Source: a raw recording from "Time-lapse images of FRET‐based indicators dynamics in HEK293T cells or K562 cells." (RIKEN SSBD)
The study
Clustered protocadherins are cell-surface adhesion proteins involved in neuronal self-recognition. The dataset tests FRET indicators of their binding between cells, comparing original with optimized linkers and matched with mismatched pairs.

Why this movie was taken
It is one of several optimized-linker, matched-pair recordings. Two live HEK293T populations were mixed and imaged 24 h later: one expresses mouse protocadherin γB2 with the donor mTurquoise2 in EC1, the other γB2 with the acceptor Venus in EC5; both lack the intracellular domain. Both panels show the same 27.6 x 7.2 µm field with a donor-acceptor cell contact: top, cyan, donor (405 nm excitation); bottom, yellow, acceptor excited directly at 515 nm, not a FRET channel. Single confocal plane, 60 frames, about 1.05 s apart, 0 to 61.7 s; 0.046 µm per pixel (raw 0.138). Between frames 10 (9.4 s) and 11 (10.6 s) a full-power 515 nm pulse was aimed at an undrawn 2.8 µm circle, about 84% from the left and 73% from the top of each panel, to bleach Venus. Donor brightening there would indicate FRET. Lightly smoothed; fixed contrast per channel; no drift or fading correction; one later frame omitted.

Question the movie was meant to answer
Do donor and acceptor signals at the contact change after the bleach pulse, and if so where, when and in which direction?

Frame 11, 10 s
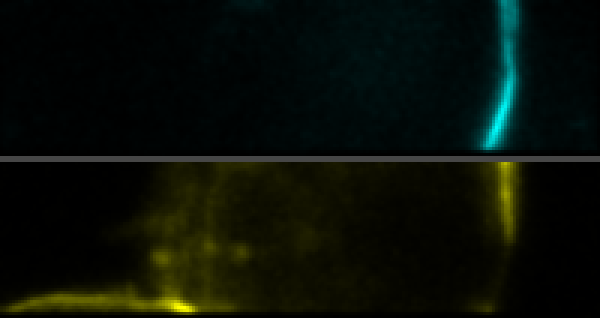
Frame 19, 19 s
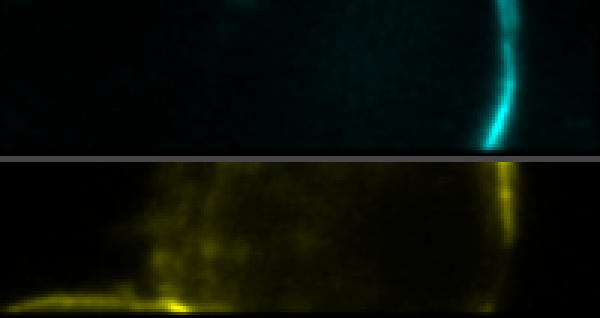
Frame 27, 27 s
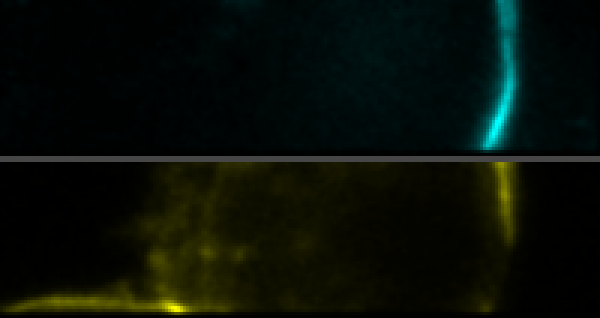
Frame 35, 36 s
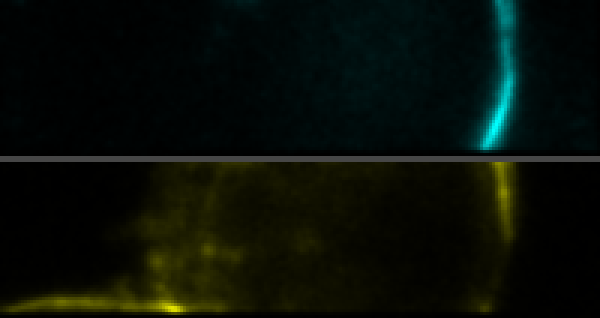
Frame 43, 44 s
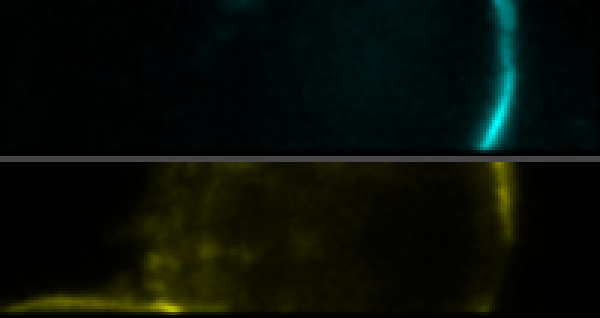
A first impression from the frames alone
Unbleached contact loses Venus by imaging fade without the donor rise that the FRET reading predicts. Seen: Venus on the upper contact fades steadily, by more than the roughly one-quarter loss on the donor-free membrane, yet mTurquoise2 there does not rise and ends slightly dimmer. Below the boundary, an 85-90% Venus loss raised the donor by about 60%. Simple proportional scaling (inference) would give a rise of roughly 15% or more for a one-quarter Venus loss. The missing rise needs an explanation: donor photobleaching of similar size, loss of both signals by tilt or defocus, several acceptors per donor in a cis-linked array (the first Venus losses then unquench little), or a pulse-specific contribution to the donor jump such as a cyan-emitting Venus product. This is an internal consistency test of the FRET reading that the movie already contains.

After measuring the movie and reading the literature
Donor rises briefly, then dims and broadens
In this one contact, the donor on the stretch not hit by the pulse does brighten slightly as the acceptor fades, then dims and blurs late in the movie, as it also does where almost no acceptor is left, so the missing rise is not by itself a contradiction of the FRET reading, though why the donor dims is untested.

First, what went against my reading. I took the late donor fall to be tilt or defocus of the whole contact. That should widen both lines, but the donor line widens (rows 9-16: 5.46 to 6.61 px) while Venus does not (5.61 to 5.24). A width correction fitted on Venus-dead rows left only 3% hidden donor rise in the upper contact, against 9-13% expected. The tests that would decide, a z-stack, a donor-only contact, graded bleaching or lifetimes, cannot be run here.

What is seen, in one contact: when the pulse removes about 90% of Venus, donor brightens about 1.7-fold. On the unbleached upper stretch Venus falls to 0.54 of its start, against 0.71 on donor-free membrane, and donor ends at 0.91. But the donor does rise first, by 6.5% at frames 19-24 (interval 4.6-8.7%). Before any pulse, the lower contact gained 4.5% donor for 8.6% Venus loss, about what FRET predicts. The early upper rise is still smaller than predicted (1.07 against 1.08-1.19).

The late fall need not involve FRET. In rows 29-36 Venus is almost gone and constant, yet donor falls by about 20%, while the bottom rows lose nothing. Donor dims where its line broadens. Uniform photobleaching does not fit. Whether the plane, or the donor membrane alone, changed is untested. Corrections for this loss give an upper rise anywhere from 8-10% (nearest rows) to -8% (farthest), so the size of the hidden rise is not established.

In five other movies, flank donor ended higher in 5 of 7 flanks but below the Stern-Volmer prediction in 5 of 7. Pre-pulse rises occurred in 3 of 3 optimized and 0 of 2 original-linker movies, mostly not individually significant. Original-linker contacts with the same Venus loss jump only 1.16-1.21-fold, which argues against a large pulse artefact. Multiple acceptors per donor, or unpaired donor in the upper contact, could explain the remaining shortfall.

The source paper, PMC8593154, measures the bleached circle over ten frames on either side, with no fade or focus correction described. Such caveats are well known in acceptor-bleach FRET (AccPbFRET).

Conclusion: the end-of-movie divergence is real, 'no donor rise' is not, and the claimed contradiction is not shown, because donor also falls where FRET cannot change. A shortfall of uncertain size remains.

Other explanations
(a) Plain mTurquoise2 photobleaching: about 10% as main cause. For: would offset the rise. Against: Venus-dead zones of the five other movies change only -5 to +6%; main core does not fade for about 25 frames and rows 45-47 end at 1.02; FRET protects donors from bleaching.

(b) Several acceptors per donor or a cis array, so first Venus losses unquench little: about 10% as main cause, perhaps 30-35% as contributor. For: at the pulse edges donor gain is below the linear line, near Stern-Volmer (Venus 0.49: 1.26 against linear 1.39, SV 1.30); early upper rise is short of prediction; 5 of 7 flanks elsewhere are short. Against: out-of-focus Venus or lower local FRET bends the curve the same way; pre-pulse rise on the lower contact is about as predicted; early upper rise is short even of Stern-Volmer; it cannot end below its start.

(c) Pulse-specific donor gain (cyan photoproduct or cyan FP photoactivation): about 5% as main cause. For: 10-15% photoactivation of CFP is published. Against: 2 of 2 original-linker movies with the same Venus loss jump only 1.16-1.21x; donor also rises before the pulse. A small contribution is not excluded.

(d) Lower FRET or excess unpaired donor in the upper contact: about 10% as main cause, 30% as contributor. For: donor line there is wider and offset from Venus by 0.7-1.2 px, and a 12% Venus loss at row 16 gave only +3% (SV 6%). Not testable here.

(e) Extra Venus loss on the contact from sensitized bleaching: weak; pre-pulse loss on the lower contact (8.6%) is close to donor-free membrane (about 9%). But the upper contact loses more (13%), unexplained.

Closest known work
PMC8593154 (opened): nearest; same constructs, assay and data. Reports dequenching in the circle; does not, in passages read, analyse the unbleached contact. What is left as new is only a quality-control note on one contact.

PMC2571114, AccPbFRET (opened in part): lists image registration, unwanted donor bleaching, partial acceptor bleaching and photoproducts as known errors. Same class of caveat; before/after image pairs, not a changing live contact.

PMC3072413 (opened in part): CFP and Cerulean rise 10-15% under YFP-excitation light; mTurquoise2 not seen in the passages read.

PMC8160235 (opened in part): mTurquoise2/YPet acceptor bleaching in HEK293T; controls showed no YPet photoconversion contribution; not cell contacts.

PMC11830823 (search abstract only): γB4 without its intracellular domain forms ordered zigzag arrays; background to the cis-array rival, no FRET.

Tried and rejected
- Peak instead of line integral: rejected; the donor line broadens, which exaggerates the loss (upper peaks to 0.66-0.87).
- Saturation: rejected. Integration half-width 6-12 px: same result.
- Shared tilt or defocus as a settled cause: withdrawn, because Venus does not broaden.
- Exchange of bleached and unbleached Venus as cause of core donor decline: rejected, Venus there does not recover.
- Whole bleached zone as one donor-fade standard: not usable, rows lose 0 to 20%; with it (rows 29-45) the corrected upper rise vanishes (-0.5%).
- Cyan haze as a donor reference: rejected, it rises about 37%, probably autofluorescence.
- Projection or averaging: single confocal plane, no projection. The 0.8-px smoothing acts equally over time and cannot make a late change; my row and frame averaging could hide local structure, but the time course shows in separate bands. One frame after the series is left out and was not checked. Fixed contrast was linear; its black level could shift ratios slightly.

